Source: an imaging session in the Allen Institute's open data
# Two kinds of VIP activity in visual cortex, one of which needs the mouse to run

In a mouse that knows a set of pictures well, the VIP interneurons of visual cortex are expected to fall quiet when a picture appears and to climb in the pause before the next. In this patch of primary visual cortex, only 6 of 29 cells had that rhythm over the task as a whole. Fifteen did the opposite: they rose after each picture and dipped when one was left out. Their responses also came with a condition. When the mouse stood still, they all but vanished, while the conventional rhythm carried on.

The mouse made the session more revealing by giving up. About 26 minutes into its task it nearly stopped licking for water and took to running. The same cells can therefore be compared during work and idleness, slow and fast running, and changes of picture that were answered or let pass.

## The circuit and the experiment

VIP cells are inhibitory neurons named for the vasoactive intestinal peptide they make. Other work has shown that they mainly inhibit somatostatin cells, which in turn inhibit the excitatory pyramidal cells. An active VIP cell can thus release nearby pyramidal cells from inhibition. Somatostatin cells inhibit VIP cells in return, so the two classes compete. In visual cortex, VIP cells are more active during running, and they prefer small or faint stimuli to large, strong ones (Dipoppa et al., 2018; Millman et al., 2020).

The cells here lay 175 micrometres deep, in layer 2/3 of an adult female mouse. They carried the calcium indicator GCaMP6f and were imaged 31 times a second for 75 minutes. Eighteen were bright cell bodies. The other 11 were faint, and some of these may be dendrites. All are called cells below.

The head-fixed mouse was free to run on a disc. One of eight natural pictures flashed for 0.25 s, followed by 0.5 s of grey, and repeated until another took its place. A lick after the change earned water. The mouse had seen these pictures in 16 earlier sessions. The hour of the task held 254 changes, five with free water, and 174 omissions, in which a flash was left out. Five minutes of grey screen came before and after, and a 30 s film shown ten times closed the session.

The mouse worked poorly even at first. In the first 26 minutes it licked prematurely on most trials and caught 27 of 62 changes. After that it caught 9 of 187, and its time spent running rose from 48% to 89%.

Activity is given as a percentage of each cell's baseline fluorescence, after removing the glow of the surrounding tissue. The baseline is mostly background signal, so the values are small and bright cells weigh most in averages. A ± sign gives the standard error. The measurements all come from this one session; the mechanisms offered for them are interpretations.

## Neighbouring cells take turns

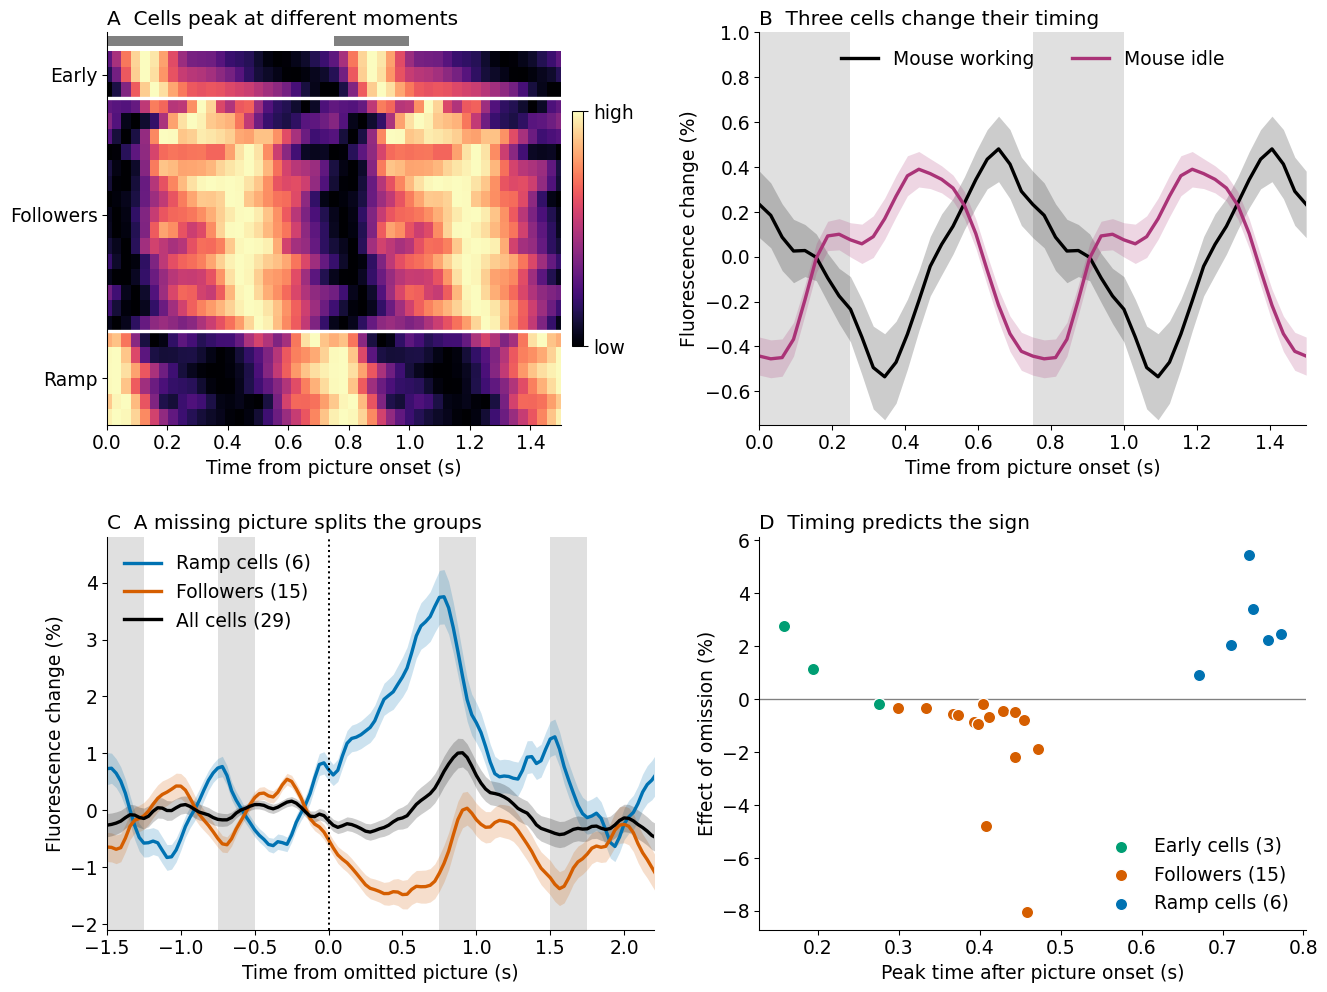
*A: each row is one rhythmic cell's average cycle, shown twice and scaled to its own range; grey bars mark pictures. B: the average of three cells that changed their timing, during running. C: averages around an omitted picture. D: each cell's timing during ordinary flashes against its response to omissions.*

Twenty-four of the 29 cells rose and fell with the flashes more consistently than chance allows, but at different moments. Three **early cells** peaked 0.16 to 0.27 s after picture onset. Fifteen **followers** began to rise about 0.1 s after onset and peaked at 0.30 to 0.48 s, after the picture had gone. Six **ramp cells** were suppressed by the picture, climbed through the grey, and peaked at 0.66 to 0.78 s, about when the next picture arrived.

Most cells kept their place in the cycle. Between the working and idle parts of the session, the typical peak moved by only 0.05 s. The borders were soft, however. Three bright cells peaked like ramp cells while the mouse worked, near 0.7 s, and like followers afterwards, near 0.4 s. One counts as a follower overall, and in the other two the rhythms cancelled. At least two cells were also excited by some pictures and suppressed by others.

The groups were intermingled in the tissue, with no sign of clustering. Nor were they opponents on slower timescales. From second to second during running, the followers and ramp cells tended to wax and wane together, with a correlation of 0.44 between group averages.

A plausible arrangement is a shared slow drive, on top of which each picture delivers both excitation and inhibition. In followers the excitation wins. In ramp cells the inhibition, perhaps from somatostatin cells, wins and then wears off. Molecular subtypes of cortical interneurons are known to differ in how brain state affects them (Bugeon et al., 2022), but the cells that changed sides suggest a shifting balance of inputs as much as fixed types.

## A missing picture pushes the groups apart

A cell's timing during ordinary flashes predicted what it did when a flash failed to come. Measured 0.35 to 0.75 s after the picture was due, all six ramp cells rose significantly, by 2.7% on average. All 15 followers fell, eight of them significantly, by 1.6% on average, though by only 0.7% in the typical cell. Across the whole population, ten cells rose, including two early cells, and eight fell, so that the net effect was nil (−0.1 ± 0.2%).

That balance was fleeting. The population first dipped by 0.4 ± 0.2% and then climbed, standing 0.7 ± 0.2% above its usual level as the next picture arrived. By then 11 cells were significantly raised and only one was still lowered.

The pattern across cells was nearly identical in alternate omissions (correlation 0.92). Running speed and pupil size did not change measurably during the gap, and the surrounding tissue changed by less than a tenth as much as the two groups did.

The ramp cells gave no sign of registering the moment when the picture was due. They were climbing at 4.9% per second just before it, and at 3.3 and then 5.2% per second through the two halves of the extra gap. They stopped only when a real picture arrived, and lost most of the rise within 0.3 s. Continued recovery from suppression could explain this, without any signal of surprise. Electrical recordings in the same task likewise found uninterrupted ramps in visual cortex (Nitzan and Buzsáki, 2025). The followers' fall probably needs no special mechanism either, since they simply missed a dose of excitation.

What stands out is the mixture. Garrett et al. (2020) found that familiar pictures suppress 60% of VIP cells, and that 55% respond to omissions. Picture-driven activity dominated only with novel pictures. Here about a third rose during omissions, by a different criterion, and picture-driven cells prevailed despite long familiarity. During running they outnumbered ramping cells 14 to 8 while the mouse worked, and 19 to 5 afterwards. The mouse's weak engagement, its heavy running or the small sample could each be responsible.

## Running switches the followers on

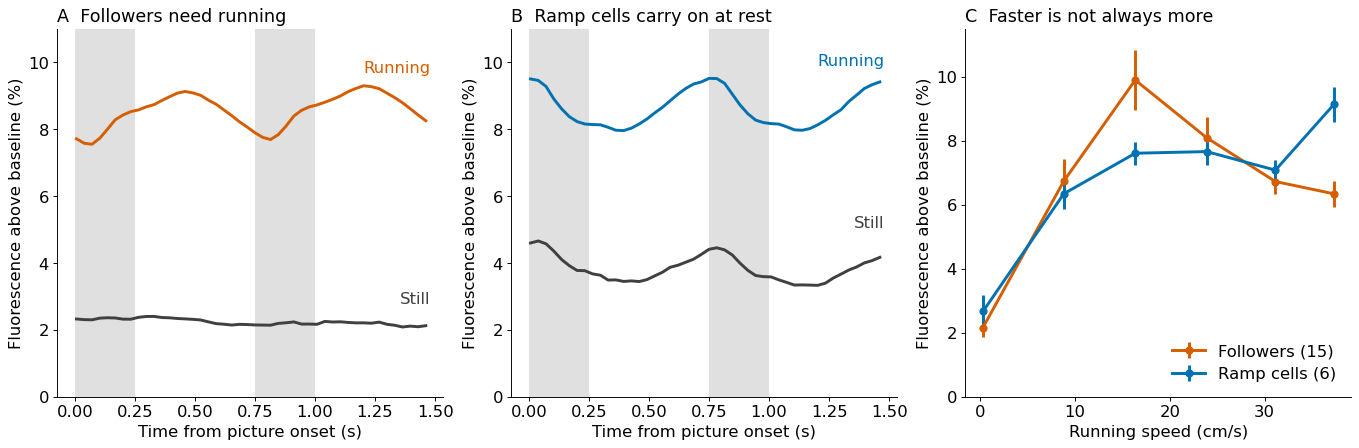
*A and B: average activity over two flashes, with the mouse running or still. C: activity against speed after the mouse had largely stopped working.*

Running raised the activity of 27 of the 29 cells during the working period. Its effect on visual responses was more selective. The followers' swing from trough to peak with each flash was 1.38% during running, half of it supplied by two very bright cells, and 0.08% at rest, which is indistinguishable from zero. The ramp cells' swing fell only from 1.52% to 0.94%. Taken one at a time, the typical follower kept about 5% of its response at rest and the typical ramp cell about 60%. Ramp cells also still rose during omissions at rest, although one cell supplied most of that rise.

Faint cells did not create the difference, for the eight bright followers dropped from 2.15% to 0.06%. The mouse usually licked when it stood, but the difference held in stretches without licking, and within the working period alone. Arousal, as far as the pupil reports it, did not account for it either. With pupil size matched, the followers' swing was 1.19% in running and 0.21% at rest.

Faster running did not bring the followers more activity. Late in the task they averaged 2.2% above baseline at rest, 9.9% at about 16 cm/s, and 6.3% at about 37 cm/s. The ramp cells reached 9.1% at the top speed, but one cell produced that last rise and the other five together stayed about level. Because the mouse chose its own pace, moderate speeds may simply mark its more attentive moments.

A threshold would explain the switch. Pictures alone may leave followers just short of firing, and an input tied to running, possibly acetylcholine, may lift them into range. Running is known to strengthen VIP responses to faint gratings (Millman et al., 2020). If these cells act on their usual targets, the cortex of a resting mouse gets a release from inhibition mainly just before each picture, and that of a running mouse gets a second one just after it.

## The cells' level of activity tells which picture is showing

VIP cells are often described as weakly tuned. Yet during running, the average activity of 26 of the 29 cells depended on which picture was being repeated. The typical cell stood at 7.5% above baseline for its best picture and 3.4% for its worst, measured on different trials from those that ranked the pictures. Preferences were partly shared: 17 cells favoured one of the same two pictures, and 15 were least active for the same one. Tuning was still a modest influence, accounting for about 11% of a typical cell's variation between one series of flashes and the next.

Together, the cells identified the picture from a single flash cycle 41% of the time in held-out data, where guessing gives 12.5%. They did just as well in the last third of the cycle, when the screen was grey, so stray light from the pictures cannot be the source. Speed, pupil, gaze and brain motion together managed 18% at best. The cells' information also depended on running. Within the working period, accuracy was 46% while the mouse ran and 15% while it stood.

The signal was sluggish. On the first flash of a new picture, the cells pointed to the old picture more often than the new one (32% against 15%). Accuracy took five or six flashes, about four seconds, to level off. This need not be a memory in the circuit, because a calcium signal that decays over about a second would produce much of the lag. The tuning itself may be inherited from nearby pyramidal cells, and could let each scene set its own level of disinhibition in this patch of cortex.

## Different cells dominate at different times

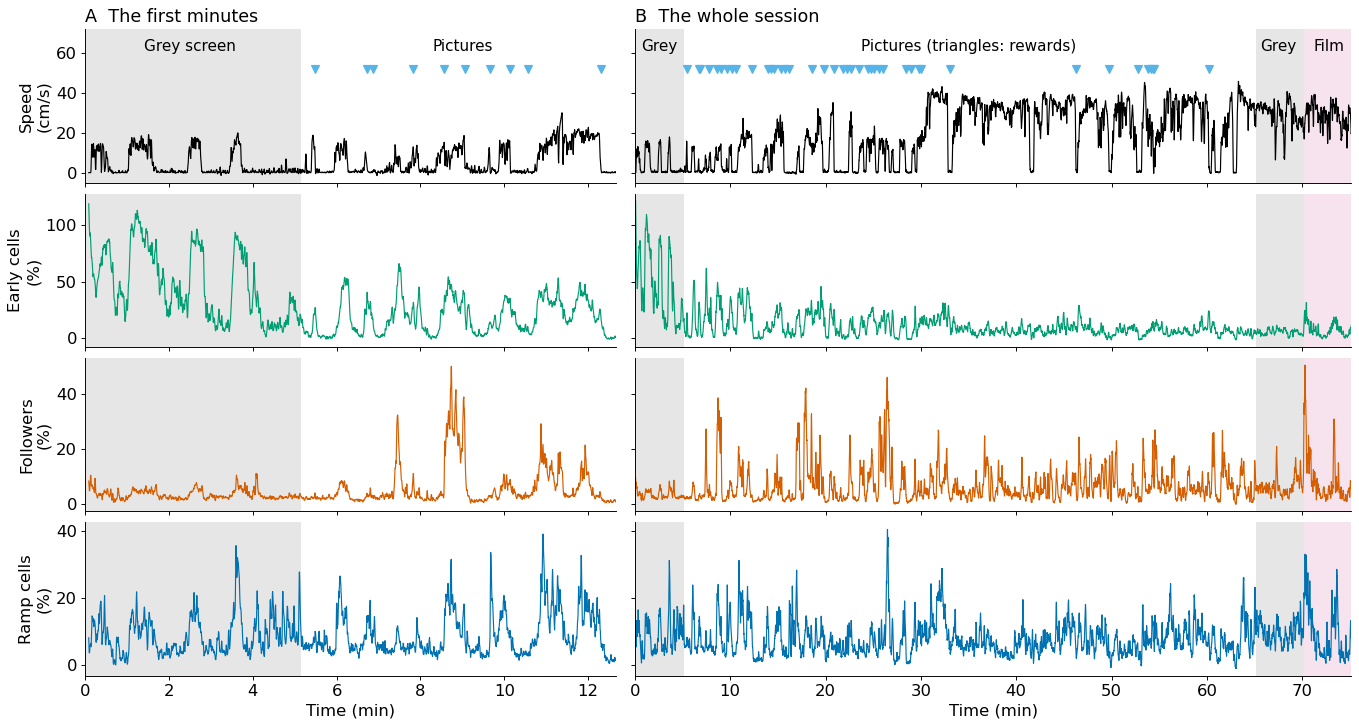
*Running speed and the average fluorescence above baseline of the three groups. The task begins at 5 minutes. The vertical scales differ.*

On the opening grey screen, running belonged chiefly to the three early cells. Over four bouts, it lifted them from 30% to 83% above baseline, while the followers barely moved (2.6% to 4.9%). In the first seven minutes of pictures, running at the same speed, about 13 cm/s, took the early cells only to 29% but drove the followers from 2.3% to 10.7%. The ramp cells roughly doubled their activity with running in both settings.

This suggests that early cells receive a strong movement signal of their own, while followers need movement and vision together. The end of the session argues against so tidy a rule. When the grey screen returned, the early cells did not recover. They averaged 5% although the mouse ran almost without pause. The followers hardly noticed the loss of the pictures, going from 7.4% to 6.6% at comparable speeds.

Time therefore mattered at least as much as the screen. The early cells may report something that wears off, such as the alertness of a newly mounted animal. But their resting brightness also fell by about a quarter to two thirds, while several other cells brightened up to twofold, so drifting focus probably contributes. Either way, a short recording would have given a very different list of running cells depending on when it was made.

## Changes still register after the mouse stops answering

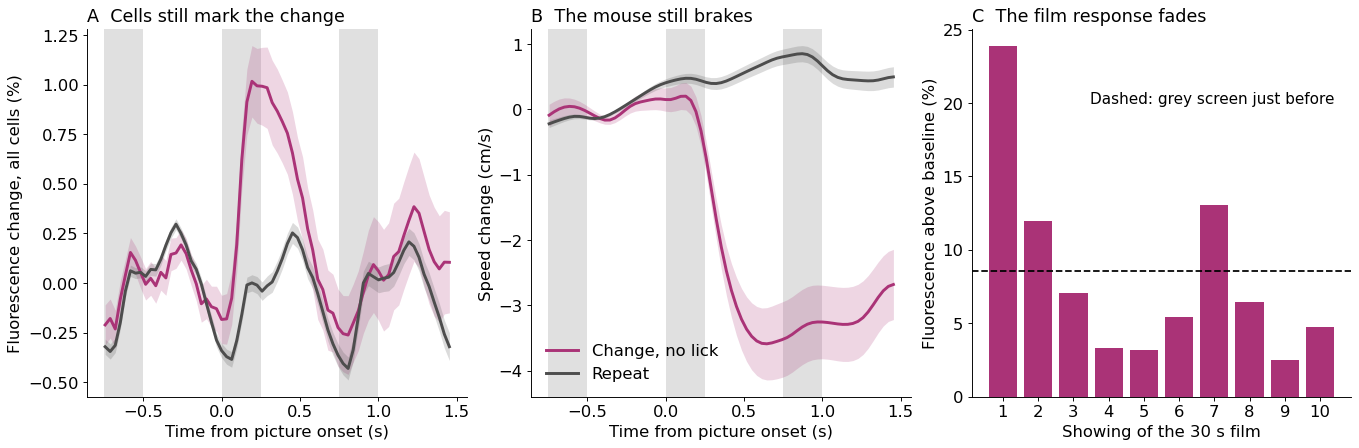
*A and B: late changes that drew no lick, compared with repeated pictures. C: average activity of all cells during each showing of the film.*

A change of picture added a brief pulse of activity, 0.9 ± 0.2% across the population, that peaked after about a quarter of a second. Twelve cells showed it significantly, drawn from all three groups, and none showed the reverse. The pulse did not depend on a lick. It measured 1.1 ± 0.4% on the 36 changes the mouse caught, and 0.8 ± 0.2% on 161 late changes that it ran through without licking, though only about 0.5% when no lick fell within half a minute.

The mouse's legs also still reacted. On those unanswered trials it slowed by 3.4 ± 0.5 cm/s from about 33 cm/s, whereas it sped up slightly after repeated pictures. At least some of the missed changes had thus been registered, if only by a reflex.

Braking is unlikely to be the source of the pulse. The cells began to rise at about 0.1 s and the braking began at about 0.2 s. The two were unrelated from trial to trial, and slowing during repeated pictures brought no pulse (0.0 ± 0.1%). The pulse did vary with the incoming picture, from −0.6% to 2.4%. It may reflect a fresh set of pyramidal inputs that have not yet adapted.

Reward brought no burst in the following second. Reward activates most VIP cells across the cortex during early learning of an auditory task (Szadai et al., 2022). Here the population dipped by 2.1 ± 0.7% after a successful lick. The mouse slowed sharply to drink, and the loss of running drive could have masked a reward signal.

## A film rouses nearly every cell, briefly

The first showing of the film raised the population from 8.6% to 24% above baseline, and 22 cells were more active then than in any later showing. The average fell to 12% on the second showing, 7% on the third and 3% on the fourth. Speed was almost the same on the first and fourth showings (28 and 27 cm/s), and pupil diameter differed by less than 1%.

Within two minutes, then, the same stimulus stopped raising the cells' average activity. The last eight showings averaged 5.7%, close to the 6.8% of the whole closing grey period. This resembles a fast version of the known shift from novel to familiar responses, although the mouse may have seen the film in earlier sessions. Internal state probably also played a part: activity rebounded to 13% on the seventh showing, and one half-minute of the task matched the first showing without any film.

The film also shows how misleading it can be to call a cell unresponsive. Twenty-six cells followed its scenes reproducibly, even allowing for the mouse's pace, which followed them too. These cells included four of the five that had no overall rhythm during the flashes. The three that did not follow the film were all faint. No cell failed every visual test, although the evidence for those three is weak.

## What this patch of cortex suggests

These 29 neighbours shared a dependence on running but did not carry one message. A minority tracked the time since the last picture, whether or not the mouse moved. A larger group reported that a picture had appeared, and helped to signal which one, almost only during running. A few cells passed from one role to the other, and both kinds of activity outlasted the mouse's interest in the task. Whether the two groups contact different targets, and so release different parts of the circuit at different moments, cannot be told from VIP cells alone.

